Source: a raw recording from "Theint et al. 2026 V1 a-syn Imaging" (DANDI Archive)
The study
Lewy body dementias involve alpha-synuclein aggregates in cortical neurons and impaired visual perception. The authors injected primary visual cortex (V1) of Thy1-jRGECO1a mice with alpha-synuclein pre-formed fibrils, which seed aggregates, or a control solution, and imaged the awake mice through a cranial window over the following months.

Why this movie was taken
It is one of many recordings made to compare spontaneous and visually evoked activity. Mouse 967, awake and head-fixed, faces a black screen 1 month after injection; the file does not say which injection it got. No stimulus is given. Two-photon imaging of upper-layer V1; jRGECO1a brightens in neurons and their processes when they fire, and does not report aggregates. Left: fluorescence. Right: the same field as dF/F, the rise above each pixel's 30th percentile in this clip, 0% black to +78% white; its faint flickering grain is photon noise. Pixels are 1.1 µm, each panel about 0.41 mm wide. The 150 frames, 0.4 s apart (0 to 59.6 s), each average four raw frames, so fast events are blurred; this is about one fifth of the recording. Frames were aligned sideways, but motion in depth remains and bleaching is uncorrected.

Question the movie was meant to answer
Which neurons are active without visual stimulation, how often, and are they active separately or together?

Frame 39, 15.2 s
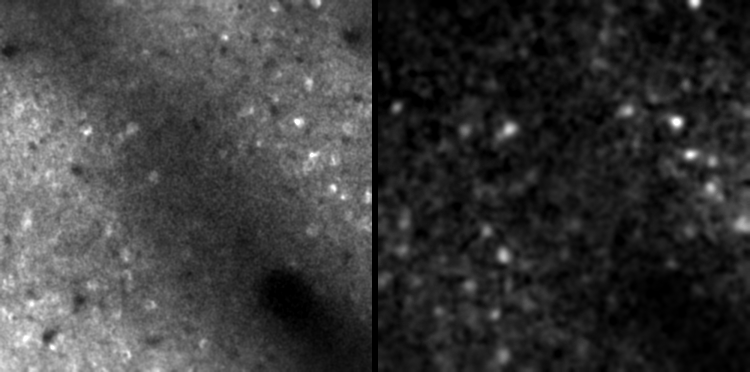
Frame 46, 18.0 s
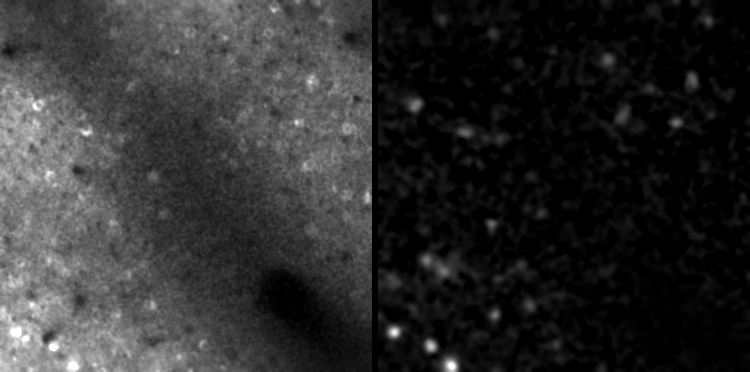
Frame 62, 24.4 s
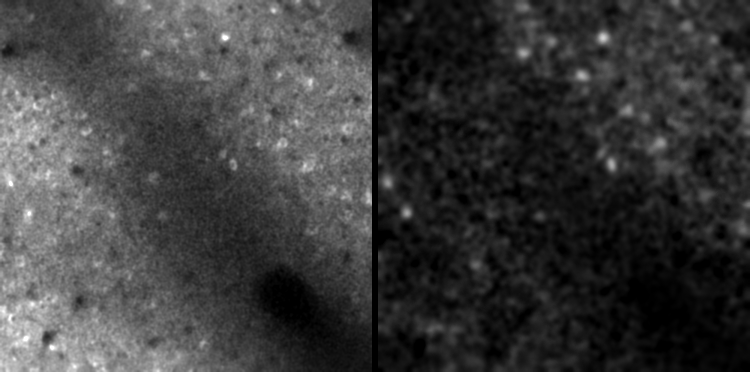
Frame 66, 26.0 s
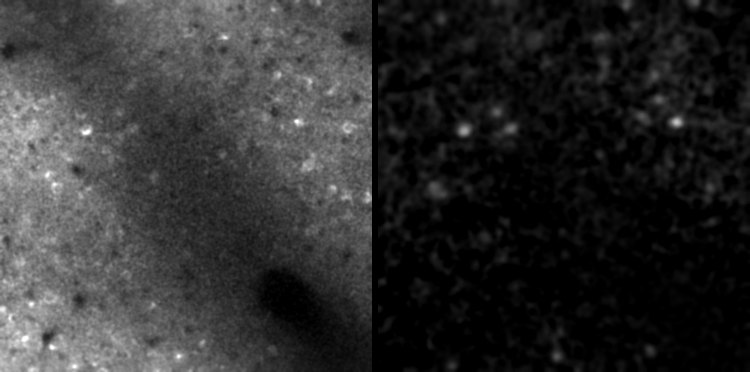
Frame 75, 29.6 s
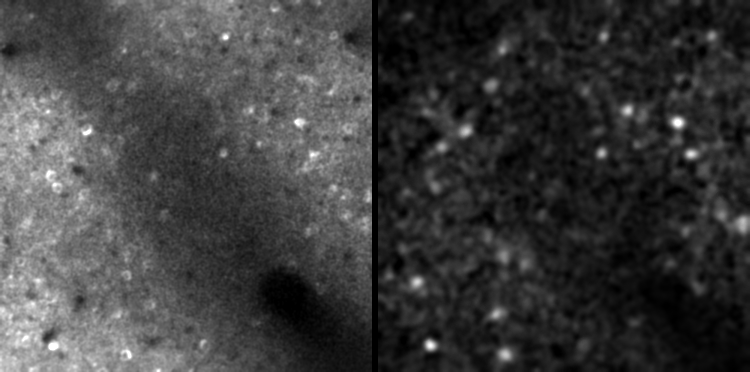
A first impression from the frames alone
Two distant neurons repeatedly fire as a selective pair. The two cells are raised together at about 8.8, 11.6-12.0, 13.6-14.0, 15.6-16.0, 24.8, 29.6, 33.6 and 46.8 s, often with most cells between them quiet. Their correlation was put at 0.7, against at most 0.34 when one trace was shifted in time. They are not locked: the left cell stays up longer at 10.0 and 34.0 s and fires alone at 58.0 s. Shared long-range input or membership of one ensemble fits better than a direct one-to-one drive. Without a stimulus, such strong selective coupling across the field stands out against weak local coupling.

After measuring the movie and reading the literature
Two distant neurons often light up together
In the visual cortex of one mouse facing a black screen, two nerve cells 0.23 mm apart brightened together at eight or more moments in a minute, but at six of eight such moments at least two other cells joined them, so this looks like part of an ordinary co-active group rather than a special pair.

What cannot be tested comes first: there is no running or pupil record, no access to the other four-fifths of the recording, no tuning, and the same cells were not found later. Cause and persistence are therefore open.

What is seen is solid. Two neurons either side of the vessel shadow, 0.23 mm apart, brighten together. Their neuropil-subtracted traces correlate at 0.73 at zero delay and at most 0.33 when shifted by two seconds or more. Against the best of all 11,175 pairs in shifted surrogates the pair survives (p 0.010; frame differences p 0.005). Both signals are compact cell bodies, and regressing out motion, sharpness and field brightness leaves 0.64. All eight listed joint times and the left cell's solo events hold. Frame averaging can merge events up to 0.4 s apart but cannot create a peak between distant cells. Saturation does not create it (0.57 in unsaturated frames). The excerpt matters more: correlation is 0.78 in the first half and 0.56 in the second, where the pair ranks only 39th.

The "selective pair" does not hold. Two more cells, at (363,222) and (292,264), correlate with both at 0.62 to 0.69, and all four are active at six of the eight joint times. As a foursome they are the tightest in the movie, unmatched in 200 surrogates (p 0.005). Distance is not remarkable: mean correlation is near zero throughout.

The best account is a scattered co-active group sharing input. Against a purely local group story, heavy neuropil regression drops the pair to 0.50 and rank 17, and removing other cells' activity loosens the group to 0.30 to 0.48. Behavioural state is thus the main rival. Some pair-specific coupling remains (partial 0.46). Event coincidence alone is weak: 8 of 14 against 4.2 by chance, p 0.028.

Far pairs above the corrected threshold occur in three of five other movies by trace, one marginally, but in only one of five by frame differences. Slow co-modulation repeats; fast coupling does so weakly.

Nothing bears on alpha-synuclein, as the injection is not stated. The source paper could not be read. The nearest paper opened, PMC8376248, describes such spontaneous ensembles in awake mouse V1 using circular-shift controls; only this single example is left as new. It is a real but ordinary observation.

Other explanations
1) Shared behavioural state (arousal, running, whisking) modulating these cells strongly. About 25%. For: each follows field mean at 0.40 to 0.48; heavy regression gives r 0.50, rank 17; coupling weaker outside 8 to 18 s. Against: pair r 0.54 to 0.64 after removing 1 to 10 components of other cells. Not testable without running or pupil records; overlaps with the main explanation.
2) Chance coincidence of two very active cells, chosen afterwards. About 4%. For: event coincidence only p 0.028. Against: all-pairs p 0.010 and 0.005; foursome p 0.005.
3) Contamination, motion in depth or frame brightness. About 3%. For: depth motion is uncorrected. Against: two compact somata in seed maps; annulus subtraction leaves 0.73.
4) Direct one-to-one drive, or an alpha-synuclein effect. About 3%. For: partial r 0.46. Against: solo events of the left cell, other members; 0.4 s frames cannot show synaptic order and the injection is unknown.

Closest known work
Nearest: PMC8376248 (opened, passages). Layer 2/3 mouse V1, awake two-photon imaging; coactive pairs found by circular shifts in spontaneous activity, grouped into ensembles and mapped in space. Same: area, state, test and phenomenon. Differs: GCaMP6, blue screen, 5 min sessions tracked for weeks, no alpha-synuclein. Left as new: only this one example.
PMC6968873 (opened, passages): mouse auditory cortex, correlated modules; differs in area, and modules more compact than chance.
PMC8643497 (opened, passages): fibril-seeded mouse S1, pairwise correlations against circular shifts; no group difference while stationary, higher during whisking. Differs: S1, striatal seeding, averages.
PMC12920449 (opened, passages): long-range correlations in awake mouse visual cortex; averages with distance, not single pairs.
PMC4725109 (not opened; abstract): pairwise correlations in cat V1, distance a main factor.

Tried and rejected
Motion or focus as common cause. Bleed from neighbours or neuropil. Exclusive pair. Saturation as cause: r remains 0.57 in unsaturated frames. Distance decay: none seen, though subtracting a local annulus can hide short-range correlation. Tracking to month 4: no match. A first run stopped on an ROI-count error and was rerun. other5's top far pairs are mostly slow drift (difference r 0.14 to 0.16), not counted as repeats.

